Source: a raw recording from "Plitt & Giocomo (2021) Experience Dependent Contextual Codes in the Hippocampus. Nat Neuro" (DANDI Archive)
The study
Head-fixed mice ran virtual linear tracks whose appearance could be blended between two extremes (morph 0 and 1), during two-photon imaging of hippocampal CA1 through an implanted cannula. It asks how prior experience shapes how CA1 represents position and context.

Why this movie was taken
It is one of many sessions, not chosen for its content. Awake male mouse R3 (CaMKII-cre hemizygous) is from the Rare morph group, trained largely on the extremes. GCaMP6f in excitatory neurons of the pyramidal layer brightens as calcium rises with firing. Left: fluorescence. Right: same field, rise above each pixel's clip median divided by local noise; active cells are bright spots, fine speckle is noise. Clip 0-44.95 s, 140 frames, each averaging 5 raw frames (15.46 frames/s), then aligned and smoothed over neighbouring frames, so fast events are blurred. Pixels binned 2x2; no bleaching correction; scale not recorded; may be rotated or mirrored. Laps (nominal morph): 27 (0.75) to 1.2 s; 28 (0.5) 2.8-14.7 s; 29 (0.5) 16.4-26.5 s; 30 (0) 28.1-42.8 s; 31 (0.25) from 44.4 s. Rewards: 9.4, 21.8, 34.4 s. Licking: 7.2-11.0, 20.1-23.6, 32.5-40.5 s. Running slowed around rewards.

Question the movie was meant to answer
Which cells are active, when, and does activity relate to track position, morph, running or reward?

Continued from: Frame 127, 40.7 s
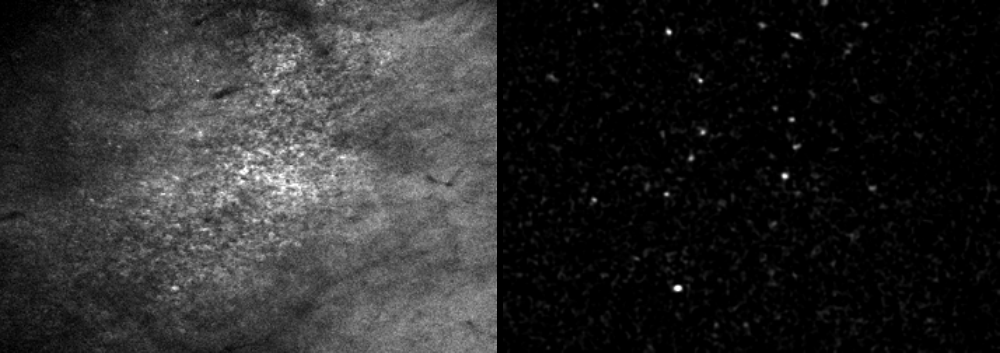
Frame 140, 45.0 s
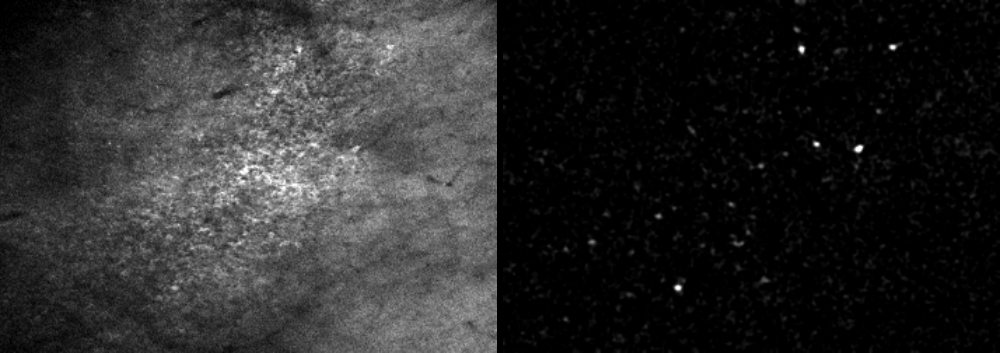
CA1 finishes lap 30, crosses the gap and enters lap 31 (morph 0.25), changing its active cells at each stage. The lower-band and mid-band cells from 40.7 s stay strong at 41.4 s, joined by two close upper mid-band cells and a touching lower-band pair. All are faint by 42.0 s, and a different set is active by 42.7 s. The mid-band cell that marked the ends of laps 27-29 is only weakly raised at the end of this morph 0 lap, which could reflect context, though one lap cannot show it.

Between laps, the band-edge cell dominates at 43.7 s, as it has at some point in every gap, then weakens as a different edge cell takes over by 44.3 s. Eleven cells have now been active in all four gaps, after laps at morph 0.75, 0.5, 0.5 and 0, so a gap or lap-transition signal recurs across contexts. The lower-band cell is strong again at 44.3 s, just before the lap, and weaker at 45.0 s. It has preceded all four lap starts, but its mid-lap firing at 40.7-41.4 s shows that it is not exclusive to the gap.

The second edge cell outlasts lap onset, while two well-separated upper cells rise at 44.6-45.0 s. They are the same upper cells that opened lap 29, and one also opened lap 28, so they probably code the track start, perhaps less strongly at morph 0. Recurring lap-related patterns favour position coding, but too few laps at each morph and varying speed leave context and reward effects unresolved.

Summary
CA1 pyramidal cells integrate CA3 and entorhinal input and fire in brief bursts; calcium entering during these bursts brightens GCaMP6f. Throughout this clip, a small, changing subset of cells was active while most stayed near baseline. Most active cells turned over within about 1-2 s and were scattered through the layer. Much of the sequence recurred. Of 23 cells active in the first 1.6 s of lap 28, 14 fired again at the start of lap 29 and 12 at the start of lap 30, against at most four in later windows. Eleven cells were active in all four gaps between laps, and one mid-band cell marked the ends of laps 27-29.

Activity thinned near reward on laps 28 (8.4-10.3 s) and 29 (21.0-23.0 s), and on lap 30 a few cells faded and returned (33.0-37.2 s). Broader recruitment came afterwards, by 12.3, 23.9 and 37.8 s, the last while licking continued. Staggered onsets and rebounds show that neither global brightness nor slow indicator decay explains the turnover. Short, overlapping place fields probably explain much of it.

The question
The movie answers it in part. Which cells are active, and roughly when, is clear. Position on the lap is the strongest correlate: population activity at matching positions was more alike than at mismatched ones in every pair of laps (correlation 0.18-0.39, against about -0.05). The two morph 0.5 laps resembled each other (0.39) more than either resembled the morph 0 lap (0.18 and 0.20). Two other recordings of this mouse point the same way, with two successive morph 0 laps alike (0.31) and a morph 0 and a morph 1 lap hardly so (0.05). Context may therefore matter, but single pairs of laps cannot establish it.

The cells at 7.1 and 32.0 s rose before recorded licking, so those licks did not trigger them. The smooth-flank cell of 7.1-9.4 s was silent before the next two rewards, so it is not a general reward-approach signal. One cell did follow all three rewards. Running slowed around rewards, so speed, consumption and reward remain confounded.

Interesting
1. One cell became strong within about 0.6 s of every reward (10.0-11.0, 22.0-23.6 and 34.9-36.9 s). It fired at about 310 cm and beyond on lap 28 but at 279-304 cm on laps 29 and 30, and was silent at 280 cm on lap 28, so a fixed place field fits poorly. In other work, some CA1 cells keep their firing at a set distance from reward when the reward moves (PMC12229899). The repeats are certain. The role is not: the cell also rose weakly before lap 30's reward, and one cell matching three windows can arise by coincidence. Omitted and moved rewards would test it.

2. The same lower-band cell fired before laps 28-31 and faded soon after the first three began, and a band-edge cell fired in every gap. Their identity is secure, and the gap set recurs after different morphs. The lower-band cell also fired during lap 30 (40.7-41.4 s), so it is not exclusive to the gap. Varying gap length would separate a transition signal from an approaching start.

3. Close neighbours sometimes alternated, including a mid-band pair that switched back by 32.0 s. Across the clip, however, one cell started as another ended about as often for neighbours as for distant cells (roughly 6-9% of pairs), so chance suffices and local inhibition need not be invoked. This agrees with the lack of local topography reported in CA1 of freely moving mice (PMC12933062).

